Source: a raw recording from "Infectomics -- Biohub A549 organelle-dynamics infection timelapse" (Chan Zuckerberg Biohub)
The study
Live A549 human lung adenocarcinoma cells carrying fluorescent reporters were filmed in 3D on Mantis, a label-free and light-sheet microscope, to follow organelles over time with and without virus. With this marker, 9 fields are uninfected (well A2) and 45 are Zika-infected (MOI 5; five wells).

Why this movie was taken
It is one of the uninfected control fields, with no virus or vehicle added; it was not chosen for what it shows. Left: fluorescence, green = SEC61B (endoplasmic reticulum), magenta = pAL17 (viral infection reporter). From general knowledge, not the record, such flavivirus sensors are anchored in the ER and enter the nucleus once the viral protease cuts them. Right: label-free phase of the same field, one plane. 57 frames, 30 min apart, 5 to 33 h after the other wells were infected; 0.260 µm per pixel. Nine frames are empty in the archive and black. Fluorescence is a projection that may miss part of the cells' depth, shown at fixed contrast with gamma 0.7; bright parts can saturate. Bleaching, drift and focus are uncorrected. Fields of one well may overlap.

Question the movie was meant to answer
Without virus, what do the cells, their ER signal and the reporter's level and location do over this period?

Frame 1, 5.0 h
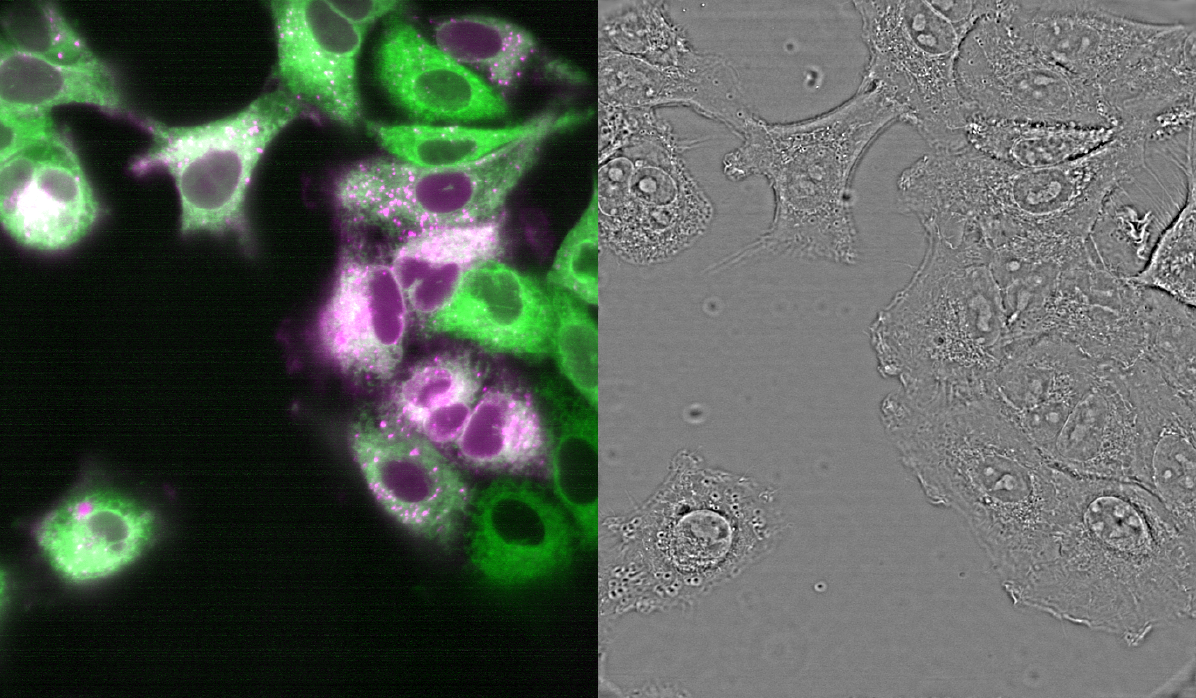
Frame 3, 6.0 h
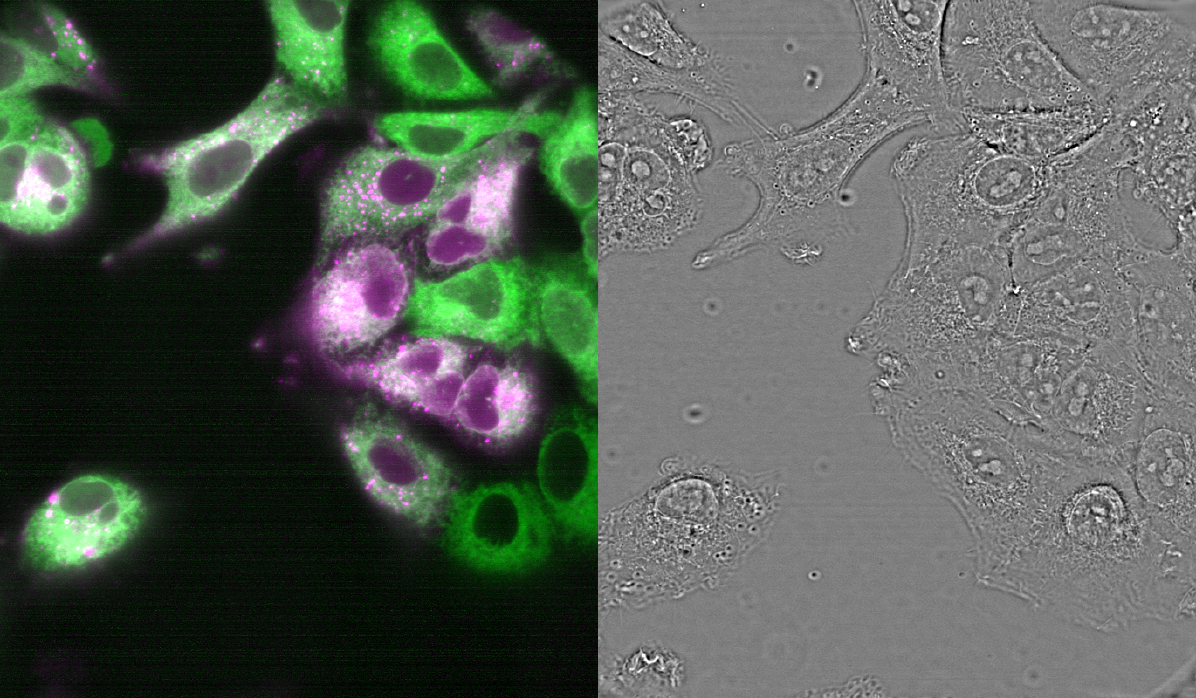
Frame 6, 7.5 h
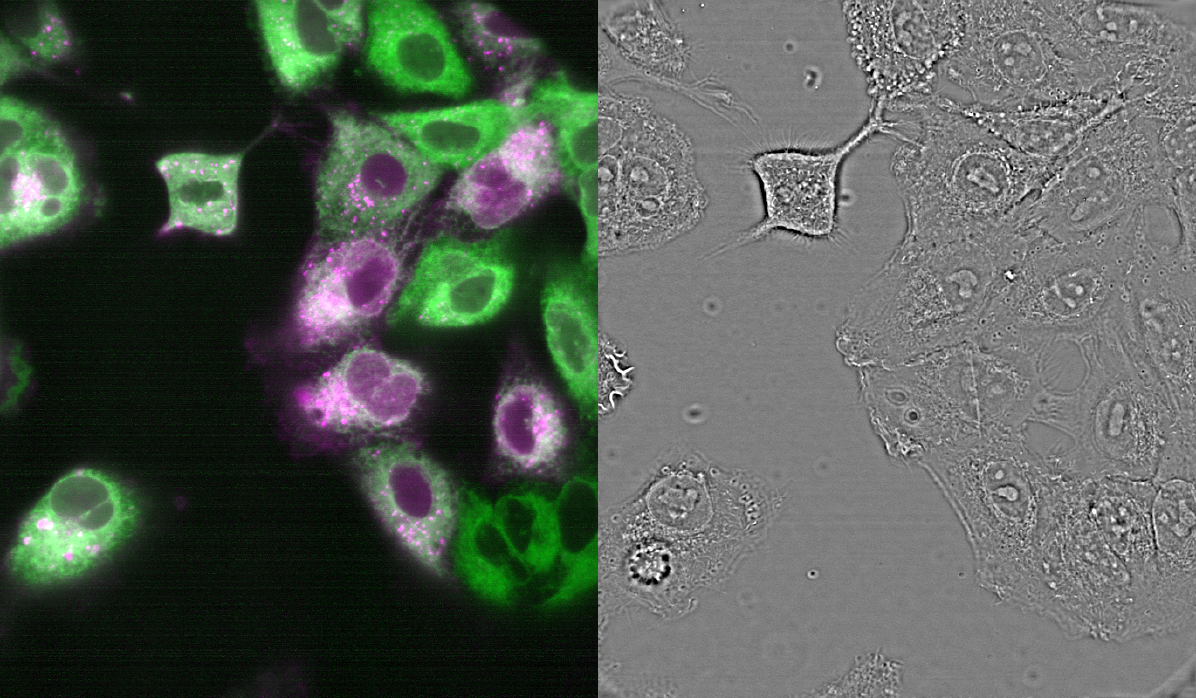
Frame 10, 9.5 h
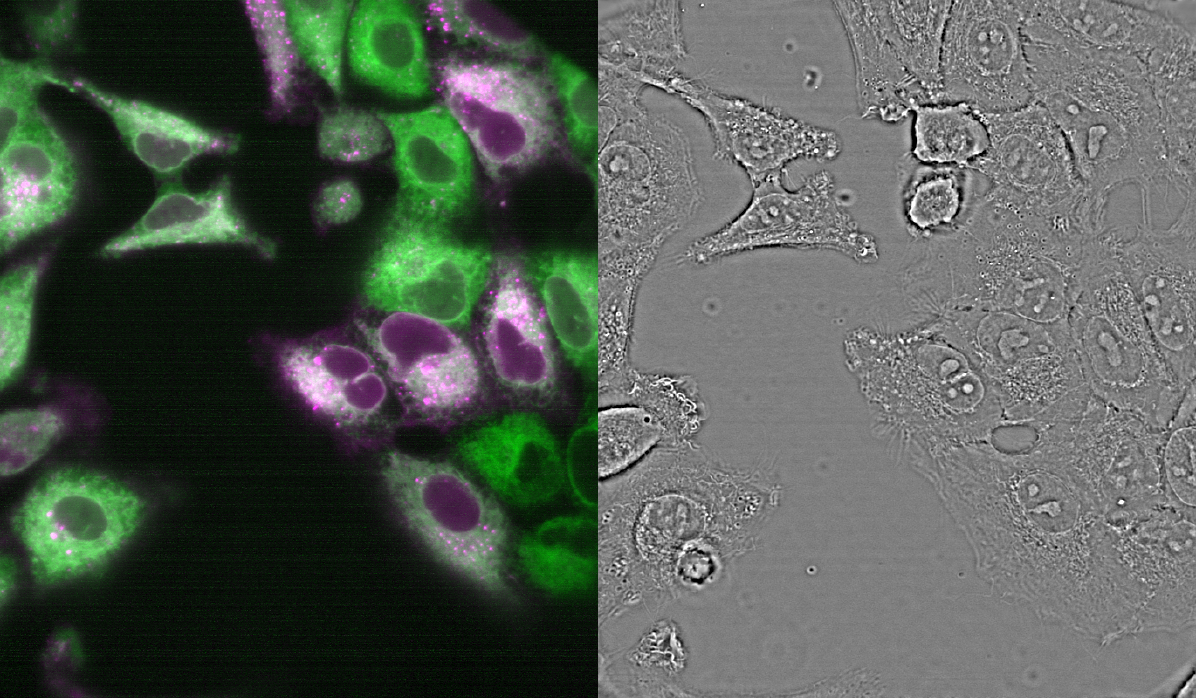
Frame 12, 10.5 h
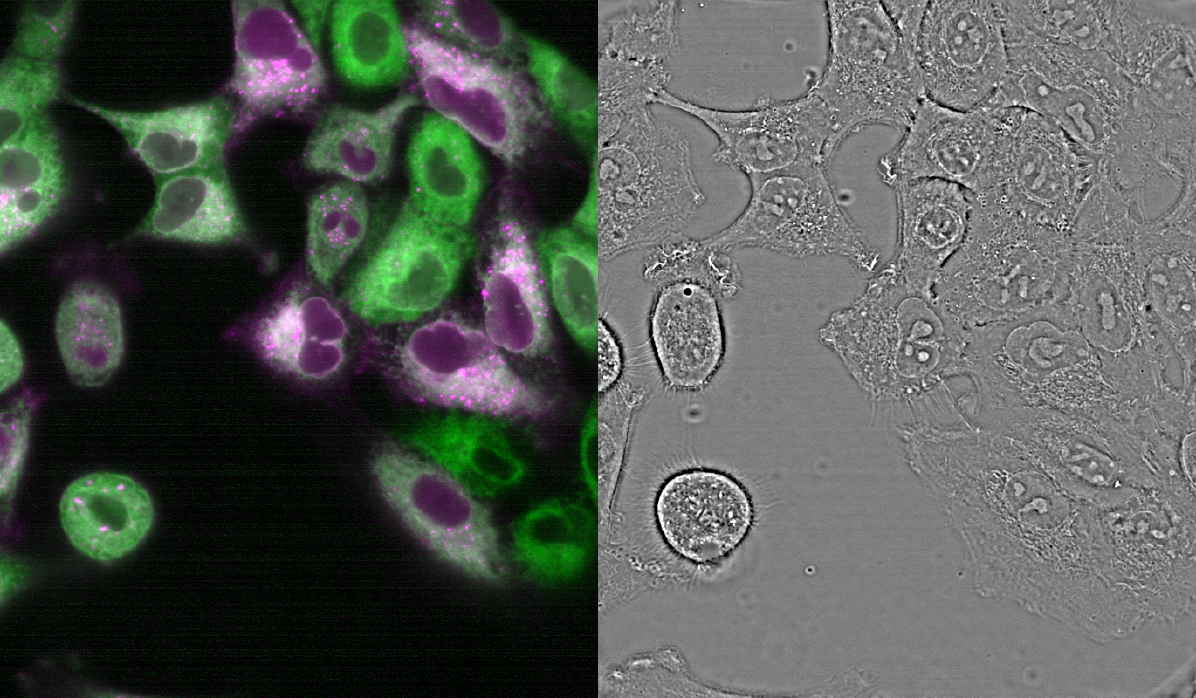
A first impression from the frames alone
Nuclear SEC61B signal also differs between cells, so it may be a poor reference for out-of-focus ER. Some nuclei are distinctly grey in both channels, with darker spots that resemble nucleoli (bridging cell at 5.0-7.0 h, central cells late in the movie). Other nuclei, despite bright ER, are almost empty of SEC61B. If the dark spots are nucleoli, part of the signal is inside the nucleoplasm and not just ER above or below. A free fluorescent tag, inner-membrane SEC61B, spectral overlap or differences in cell thickness could contribute. The notes called the bridging cell free of nuclear sensor excess because sensor matched the SEC61B share; that conclusion weakens if the SEC61B share itself contains nuclear protein or crosstalk. The apparent independence of the nuclear pool from expression may then be partly an artefact of normalisation.

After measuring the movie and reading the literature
Some nuclei hold green signal, others almost none
In an uninfected cell line carrying a green endoplasmic reticulum marker, about half of the nuclei measured in one field (9 of 19 in the last frame) also hold real green signal inside the nucleus and the rest almost none, so nuclear green is a risky reference for correcting a virus sensor.

Not testable here: z sections, single-colour controls, FRAP, blots, constructs. What the green nuclear product is remains untested.

SEC61B is an ER membrane protein, so green over a nucleus is normally read as ER above or below it. The first reader doubted this, and the pixels support the doubt. In the last frame of the main movie, 9 of 19 distinct measured nuclei are clearly green and 10 nearly empty. Over frames 30-57, no nucleus lies between 0.06 and 0.08 (72 below, 65 above). At matched ring brightness the classes differ 4.6-fold in main and 2.4- to 2.7-fold in two more fields of the same well, where the gap is less clean.

In 53 high nuclei the dark patches coincide with phase nucleoli (0.40, null -0.04); in 66 low nuclei they do not (0.05), although phase shows their nucleoli. Part of the green is therefore in the nucleoplasm. The movie is a projection: that can add ER from other planes and raise every nucleus, but would fill nucleolar holes, not create them. Averaging over cells is not involved. Gaps of 30 min and empty frames do limit the division evidence.

Sensor bleed is excluded: 8 of 28 bright-sensor infected measurements have dark green nuclei. Thickness alone is not enough: in main the sensor nuclear share is equal in both classes (0.53, 0.56). In the other two control fields it is higher in high cells (0.70/0.56, 0.65/0.60), so blur may contribute there.

A soluble tag-like product fits best; inert GFP also shows a nucleolar step (PMC6053083). Two results count against the simplest version. None of 37 sensor-negative nucleus-frames was evidently high, so the sensor construct may be involved. And daughters of a dark mother measured somewhat brighter than she did (0.041-0.081 against 0.033), although they look dark by eye. Only one grey mother was followed (two grey daughters).

Practical meaning: the nearest paper, FlavER (PMC9640912), divides nuclear reporter by nuclear ER marker. Here that ratio differs two- to six-fold between uninfected classes, and infected high cells (2.11) overlap uninfected low cells (2.0-2.7). Sensor nucleus over sensor ring separates medians better (0.53-0.70; 2.15-2.39), with some infected cells still low. The earlier note that the bridging cell lacks excess nuclear sensor is unsafe: its share, about 0.5, is ordinary for these controls, and its green denominator is raised. Whether the sensor pool is independent of expression was not tested.

Free tag contaminating a marker is a familiar kind of problem; this is a quality warning for this line, from one control well and two infected wells.

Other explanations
1. Out-of-focus ER or cell thickness: sets the low floor (about 0.1-0.25 of ring) and may add to the high class in other2 and other4 (sensor share higher there). It does not predict nucleoli printed in green, nor a 4-fold change at matched ring. About 5% as main cause.
2. Sensor-to-green bleed: in infected cells, 8 of 28 listed nucleus-frames with sensor 0.25 or more have green below 0.05 (lowest: sensor 0.36, green 0.019). High nuclei also occur with little sensor (green 0.156, sensor 0.021). About 1%.
3. Green-to-sensor bleed: median 1.4%, maximum 7.1% of ring in 37 sensor-negative nucleus-frames. Too small.
4. Inner-nuclear-membrane SEC61B or invaginations: rim or lines, seen in some dark nuclei, not a diffuse fill with holes. About 2%; no z section to exclude it.
5. A green product linked to the sensor construct (for example a recombinant between the two vectors): fits the 0 of 37 sensor-negative cells. A version of the soluble-product reading; cannot be separated here.
6. Autofluorescence: not tested with unlabelled cells; unlikely at this brightness.
7. Clipping or display: frames 12-29 excluded for a clipped black level, saturated rings removed. Rejected for the statistics; the bridging cell at frame 1 is partly saturated.

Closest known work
Nearest: PMC9640912 (opened), FlavER dengue reporter. Same: ER-anchored NLS sensor with an ER marker; the Methods divide nuclear reporter by ER-marker signal in the same nuclear region to correct widefield background, and the paper notes a non-specific mCherry proteolysis product on blots. Different: luminal KDEL marker on the same polypeptide; no two-class nuclear marker in the passages read. Left as new: only that in this SEC61B line the nuclear marker itself falls into two groups, so that kind of ratio would mislead.
PMC12336820 (opened): same sensor family; nothing on nuclear ER-marker heterogeneity in passages read.
PMC6053083 (opened): inert GFP shows a concentration gradient at the nucleolus boundary; fits a soluble tag, not an ER marker.
PMC4582399 (opened): GFP-Sec61b is an ER marker; a frameshifted form lacking the membrane segment, where made, is in nuclear aggregates, unlike the diffuse signal here.
PMC6679011 (opened): nucleolar density and probe mobility; general support.
PMC4542544 (abstract only): recombination between fluorescent proteins in viral delivery; a lead, not a test.

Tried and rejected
Automatic nuclear growth failed for several daughters after division (implausible areas). The measured dark-mother daughters were brighter than their mother, which counts against strict inheritance. Fractional dip was not diagnostic in low nuclei (0.32 against 0.24 in high; noise-dominated); replaced by absolute dip (0.027 high, 0.008 low) and phase correlation. Low-class correlation with phase was not above null (p=0.24). Frames 12-29 were left out (clipped black level). Gaps mistaken for nuclei were removed with a floor of 0.018, which may drop the darkest nuclei. p values are pseudo-replicated and not relied on. A ratio cut misplaces a few dim nuclei (69 high by ratio, 65 by level).

